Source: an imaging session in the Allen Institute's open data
# Deep visual cortex signals a change on the retina, even when the eye itself caused it

About 375 µm below the surface of one mouse's primary visual cortex, excitatory neurons answered a new picture with a brief burst, three to five times their response to a repeated one. The mouse was paid in water for noticing new pictures, so the burst looks like the signal it needed. But a burst of similar size, in a partly different set of cells, came when the picture stayed put and the eye moved to a new position. The mouse almost always reacted to the first kind of burst and, in the few cases that could be tested, seldom to the second.

This session also holds a trap. On paper the mouse missed two thirds of the changes. Its legs show that it reacted to nine in ten. It usually stopped running in time, but its lick often fell just past the deadline.

## The cells and the task

Primary visual cortex is the first cortical stage of vision. This depth corresponds roughly to upper layer 5, whose pyramidal neurons combine input from the layers above and from the thalamus, and send the result to other cortical areas and to structures that guide movement. The layer is inferred from depth alone.

A two-photon microscope followed 242 excitatory cells in a patch about 350 by 400 µm, 31 times a second for 75 minutes. The cells made GCaMP6f, a protein that brightens with the calcium that enters when a neuron fires.

The mouse, a 140-day-old male, ran head-fixed on a disc. One of eight natural pictures flashed for 250 ms every 750 ms, with grey in between. After a variable number of repeats the picture changed, and a lick 150 to 750 ms later earned water. Licking before the change postponed it. A few flashes were skipped. The pictures were very familiar, from 37 earlier sessions. Five minutes of blank screen came before and after the hour of work, and a 30-second film, shown ten times, ended the session.

At this depth each cell's light is mixed with a strong glow from surrounding axons and dendrites. Population responses below are firing inferred from calcium, in multiples of the response to an ordinary repeat. Values called "strict" come from fluorescence with the surrounding glow removed as far as possible, which also removes some real shared activity. Counts of responding cells all use the strict signal.

## 1. One flash adapts the population, yet the picture stays legible

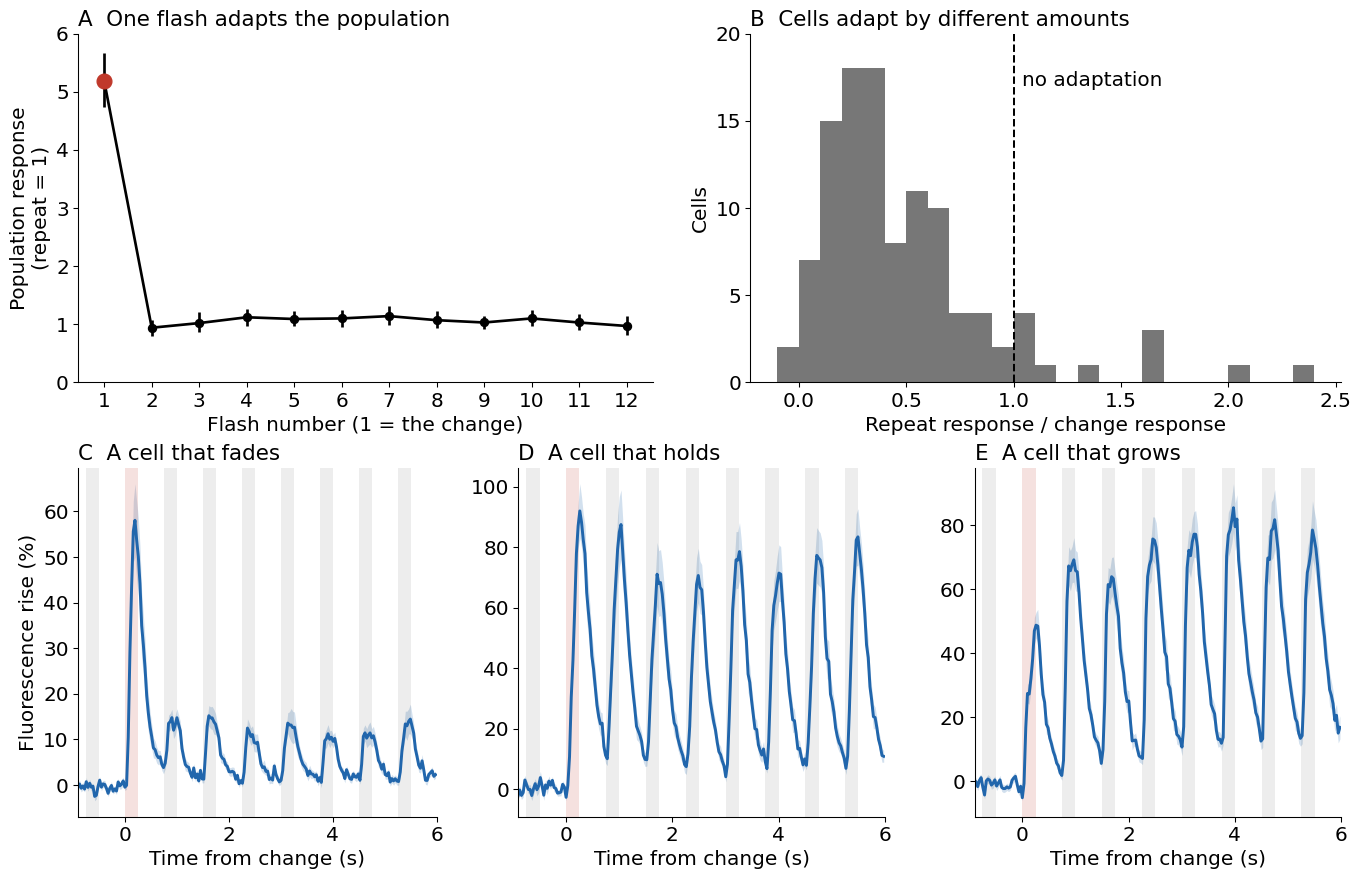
A changed picture drew 5.2 times the response of a repeat (strict: 3.2). The extra activity was detectable about 100 ms after the picture appeared and was largely over by 300 ms. By the second flash the population had already fallen to its floor, and ten more flashes lowered it no further (panel A). The mouse's habit of stopping after a change does not explain the drop: the ratio was 5.7 among flashes seen while running.

Of the 242 cells, 110 (45%) responded clearly to at least one picture, with a consistent brightening of more than 5%. Changes recruited 107 cells, 73 of them for just one of the eight pictures. Repeats recruited 53. A typical picture thus drove about 19 cells on arrival and about 8 afterwards.

The median responsive cell kept 35% of its first response (panel B). In all, 82 cells faded significantly and 4 grew with repetition, while 18 kept more than three quarters of their first response. Panels C to E show examples, with the change in pink and other flashes in grey. The degree of fading was a stable trait of each cell, correlating at 0.85 between separate halves of the trials.

What survived was enough to name the picture. The pattern across cells identified it on 98% of single repeats held out for testing, against 12.5% by chance, and did about as well without the cells that hardly faded. The population therefore carries two messages: its total says that something is new, and its pattern says what is there.

A probable mechanism is short-term depression, in which recently used synapses release less transmitter. Network models with depressing synapses reproduce both the adaptation and the errors of mice in this task (PLoS Computational Biology, 2021, PMC8480767). In upper layers, the balance between two kinds of inhibitory neuron decides whether a pyramidal cell fades or grows (Nature Communications, 2022, PMC8873261). Neither synapses nor inhibitory cells were measured here.

## 2. The burst was there on missed changes, and most misses were late answers

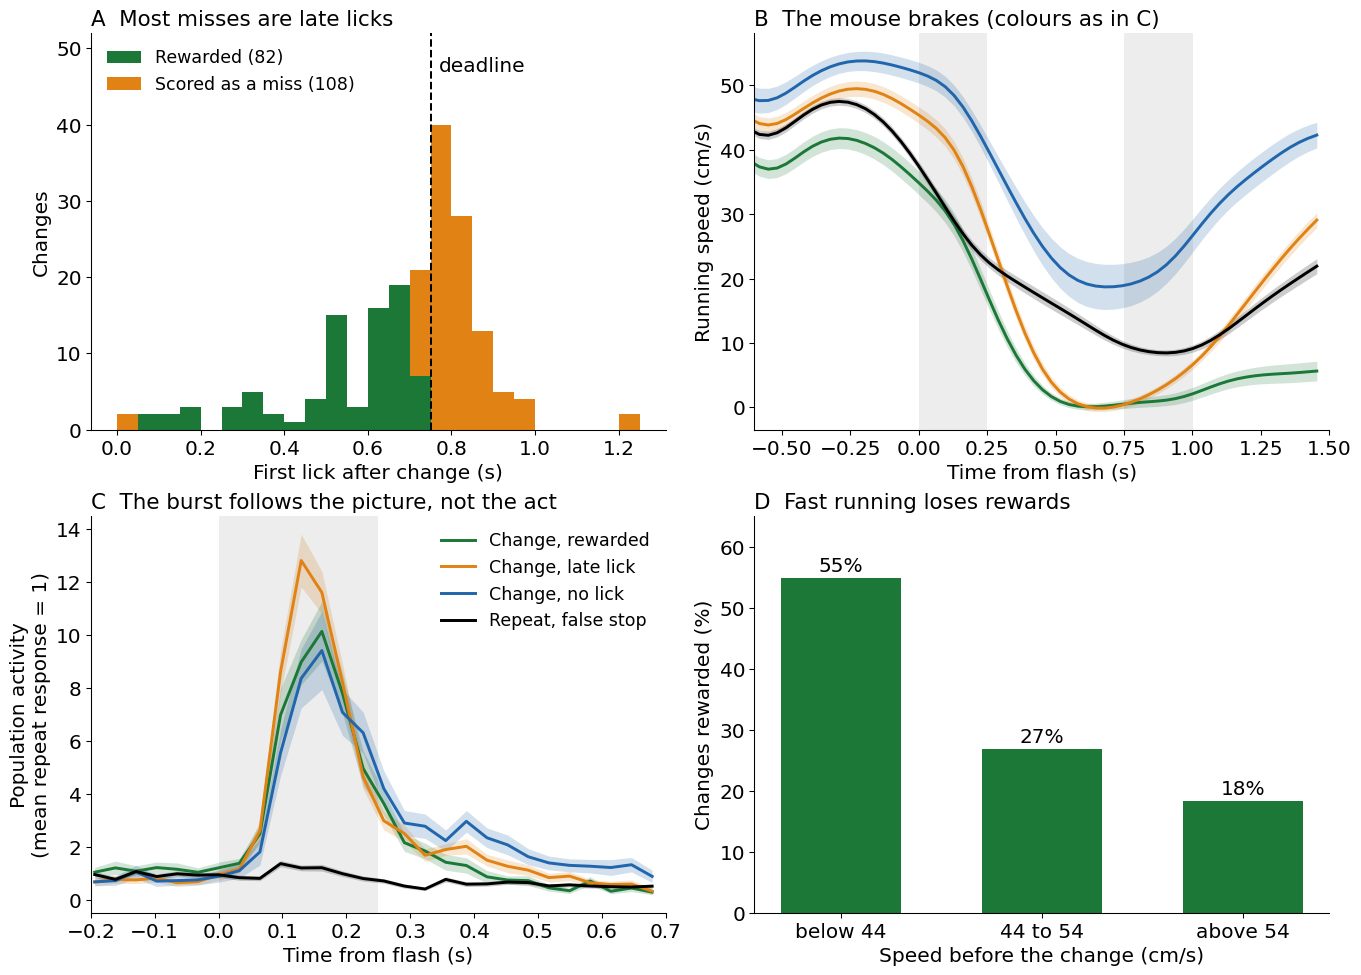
The mouse earned water on 82 of 246 changes (33%). Yet 108 of the 164 misses had a lick within 1.25 s, nearly all just past the deadline, at a median of 0.80 s (panel A; the effective deadline fell about 20 ms before the one drawn).

This animal ran at a median of 45 cm/s and braked before it licked. When it was running and had not just licked, it dropped below a third of its speed after 203 of 226 changes (90%). It did so after 13% of ordinary repeats, and after 9 of 31 sham changes, where a change was due but the picture stayed the same. Speed began to reflect the change at 160 to 190 ms, shortly after the cortex did.

The slowest third of approaches earned water 55% of the time and the fastest third 18% (panel D). Slow braking was only a small part of the trouble, though. The mouse typically came almost to a halt 0.40 s after rewarded changes and 0.44 s after those it answered late (panel B). The larger difference lay in the pause between stopping and licking, 0.22 s against 0.40 s.

The cells gave no sign of failing on misses (panel C). The burst measured 4.7 on rewarded changes, 5.3 when the lick came late and 4.7 when none came. In the strict signal it was actually larger before late licks than before rewarded ones, perhaps partly because faster running raised it. It was somewhat smaller on the 23 changes that drew no braking (4.1 against 5.3), but that difference was no longer reliable once the particular picture was allowed for.

Nor did a phantom burst precede mistakes. On 284 repeats followed by a needless stop, the response was 0.9, no larger than usual. On average these stops were under way before the picture appeared (panel B, black). Even on ordinary repeats the mouse began to ease off about 0.2 s before each flash, as though preparing to stop.

The likely reading is that these cells supply the evidence, while rhythm, guessing and the timing of the lick set the score. Comparing hits with misses in this animal mostly compares prompt answers with slightly later ones, made from a faster run.

## 3. A shift of gaze makes an old picture new

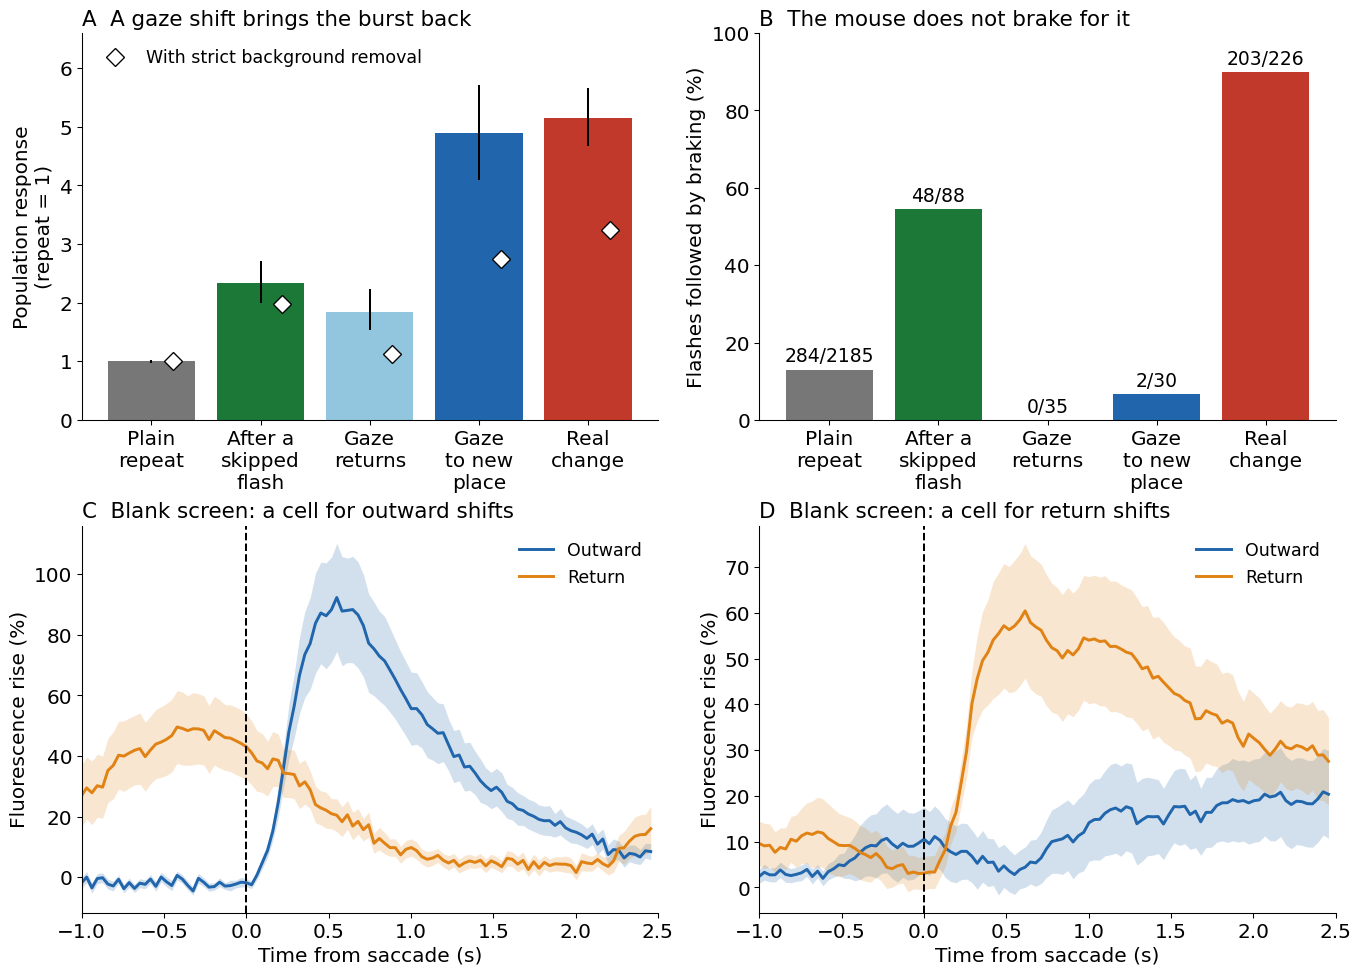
The eye made 371 saccades, or quick jumps, during the task. Most were horizontal, either outward from the resting position or back to it, and they moved the pupil by about a tenth of its width. They tended to come as the mouse set off again after a stop.

Some fell in the grey gap between two flashes of the same picture. The screen then repeated itself, but the picture landed on a different part of the retina. When the eye had gone to a position not used in the previous four flashes, the population gave a response of 4.9, close to the 5.2 for a real change (97 flashes; strict: 2.8 against 3.2; panel A). Part of this came with the saccade itself, since activity was already raised before the picture appeared. The further rise locked to the flash was about 60% of that for a real change.

The recovered activity partly belonged to the picture. Across cells, the extra response after a saccade resembled the extra response to a real change to that same picture (correlation 0.42), and not to other pictures (0.01). A general jolt of arousal would not be so specific. Speeding up without a saccade gave a response of only 1.2. Holding the eye off centre gave 1.1 once it had been there for 1.5 s.

The two bursts were not copies, however. Separate sets of real changes resembled each other far more closely (0.85). The cells that normally greeted a picture regained less than half of their extra response after a saccade, and other cells made up the total. That is to be expected if the shift puts different features in front of each cell.

When the eye instead returned to a position from which it had just seen that picture, the response was only 1.8 (76 flashes; strict: 1.1). The two kinds of saccade were of similar size. The difference held among saccades in the same direction, 3.3 against 1.8. The circuit may thus keep its adaptation to one view through a brief look elsewhere.

Two things complicate this. Fresh positions far from rest gave about twice the response of fresh positions near it, and returns nearly all ended near rest. Many returns also came just after a burst, which may leave cells tired and whose lingering calcium lowers the strict value. With these, running, pupil size and brain motion allowed for, the advantage of a fresh position was weak in inferred firing and absent in the strict signal.

The simplest mechanism is that the memory of the last flash lies in inputs tied to particular places on the retina. Moving the eye would bring rested synapses into play, and moving it back would find the tired ones again. On this reading the burst reports a change of retinal input, whatever its cause.

## 4. The mouse seemed to ignore those bursts, and the circuit held a clue to their origin

If burst size alone triggered the response, fresh gaze positions should have fooled the mouse. It braked after only 2 of the 30 that came while it was running and not licking, no more often than after ordinary repeats (panel B above), although their bursts averaged 4.1. For comparison, it braked after 34 of 43 real changes with bursts smaller than the median of those 30.

Timing may explain part of this, since saccades often came soon after a lick, when no change was due. Only 10 cases came more than 3 s after a lick, and the mouse braked on one. The evidence is suggestive but thin.

The population did carry news of the eye movement itself. On the blank screen, 85 saccades doubled its activity on average, and the rise persisted when running speed was steady. Twenty cells (8%) responded, where randomly shifted saccade times yielded none. Seventeen of them distinguished the two directions. Panels C and D show two strong examples; the first is already bright before return saccades, probably because these follow outward ones. Direction preferences seen during the task predicted the direction of blank-screen saccades with a score of 0.90, on a scale where 0.5 is chance and 1 is perfect. Activity around flash onset separated gaze-made bursts from real changes with a score of 0.94, though differences in running may contribute.

Other work has shown that the pulvinar, a higher thalamic nucleus, sends visual cortex a non-visual signal specific to saccade direction (Nature, 2022, PMC9534749). A large survey found saccade responses in about 9% of visual cortical neurons, more often in deep layers (eNeuro, 2023, PMC10506534). The cells here may receive that input, although a grey screen has visible edges and a visual cause is not excluded. It is a guess that downstream circuits use such cells to discount self-made bursts.

## 5. About a dozen cells fill the gap when a flash is skipped

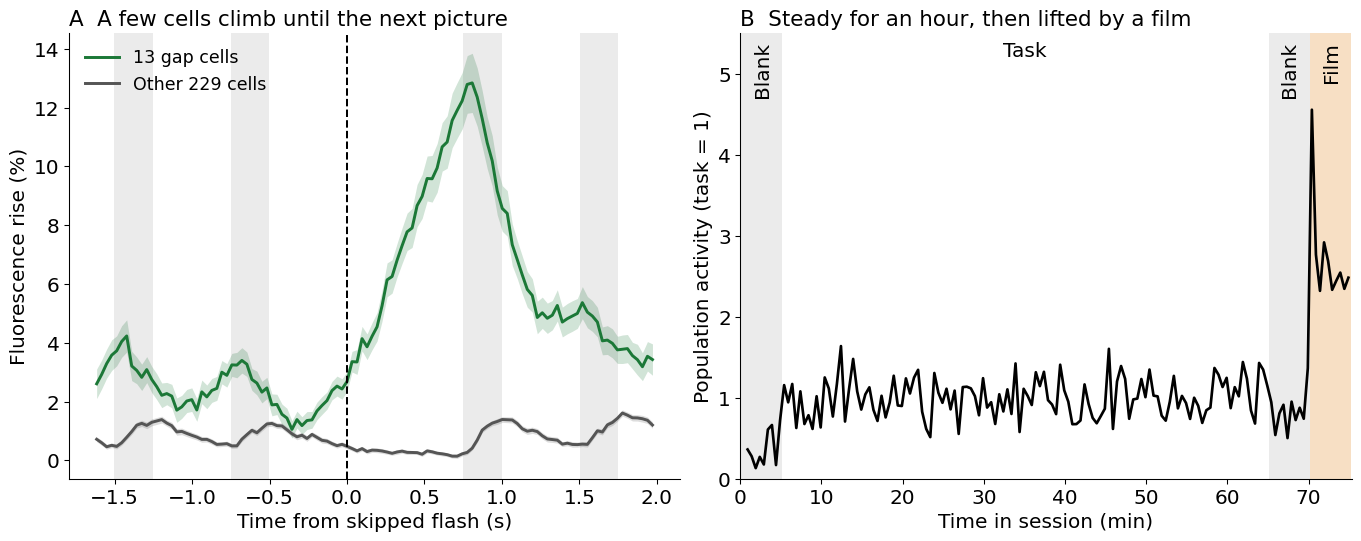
Most cells did nothing when a flash failed to come. Thirteen (5%, including two neighbours that may be one cell) climbed steadily, brightening by about 13% on average, until the next picture cut them off (panel A; grey bars are flashes). They accounted for the whole of the population's rise during the gap, and about five cells supplied most of it.

Their climb began roughly a quarter of a second before the missing flash was due, and it also began in ordinary gaps. That timing argues against a response to surprise. These cells also favoured an empty screen: they were 1.5 times as active during the long blank periods as in the task, whereas the median other cell fell to 0.3. Still, their activity late in the gap was about three times their blank-screen level, so they overshot their resting state.

A rebound from inhibition imposed by each picture would fit, though a learned sense of the rhythm cannot be ruled out. Electrical recordings in this task likewise show ramps that run straight through the omitted flash (Science Advances, 2025, PMC12094227).

The longer pause also let the picture response recover, to 2.3 (strict: 2.0). An extra 750 ms of rest thus undid about a third of the adaptation. This smaller burst did seem to fool the mouse, which braked on 48 of 88 occasions (55%). Its size did not predict which occasions, however, so the broken rhythm may have been the real cue.

## 6. Cells that are active together fluctuate together, weakly

From one repeat to the next, the cells seemed at first to rise and fall as a body, with a mean correlation between pairs of 0.14. In the strict signal that fell to 0.01. Nearly all of the apparent unison was shared with the surrounding glow, and cannot be credited to the cell bodies.

A weak coupling remained. Cells that kept responding to the same picture fluctuated together while it was showing, with a mean correlation of 0.085 across 226 pairs more than 30 µm apart. Running, pupil size, gaze, brain motion and glow together reduced this only to 0.06. The same pairs correlated at 0.02 during other pictures, and cells driven by different pictures at 0.01, though a nearly silent cell has little activity to share.

The cells answering a picture did not form a neighbourhood. Those preferring the same one lay 179 µm apart on average, the same as cells paired at random. Similarly tuned neurons in mouse visual cortex are known to connect preferentially (Nature, 2025, PMC11981947), and such wiring could produce the coupling. But among pairs driven by one picture, those that also agreed about the other pictures were no more tightly coupled. A shared input that scales whichever cells are active would explain it as well.

## 7. A steady total hides shifting cells and a large reserve

Overall inferred firing changed little across the hour (panel B of the last figure). The change burst shrank by 18% between the first and last 20 minutes (strict: 15%). Braking for changes rose from 87% to 94%, but needless stops also doubled, from 7% to 14% of repeats. The mean response of responsive cells to repeats of their best picture stayed level, at 8.0% and then 7.8% brightening. Taken over all cells and pictures, however, the strict response to repeats fell by more than a third.

Among the 110 responsive cells, 20 strengthened significantly and 17 weakened. Patterns from the first quarter of an hour still identified 86% of pictures in the last. A slow shift of gaze did not predict which cells changed. Slow changes of input strength are one possibility. A small drift of the focal plane is another, since cells that grew brighter than their surroundings tended slightly to strengthen.

The film then revealed how much of the circuit the task had left idle. It drove 141 cells reliably, including 67 of the 132 that had no clear response to any picture. Population activity rose to 2.7 times its task level, reaching 4.6 on the first showing and about 2.5 thereafter. The rise was 2.6-fold with only running periods compared, and the cells spent twice as long clearly active in the strict signal. The pupil was also 70% larger in area, so arousal or screen brightness may contribute.

Many of the quiet cells were therefore working visual neurons. A film offers more features, moves, and keeps presenting fresh input to each part of the retina, so it probably escapes the adaptation that weakens responses to repeats.

## What this session suggests

These deep cells behave as if they compare each flash with what recently fell on the same part of the retina. A new picture, a new gaze position and a longer pause each restore some or all of the response, while even the faded responses keep reporting what is on the screen. The size of the burst cannot by itself explain when this mouse stopped. Some later stage may weigh it against timing and the animal's own eye movements. That last step is a guess from one plane in one mouse, and nothing here shows that these cells are needed for the task.

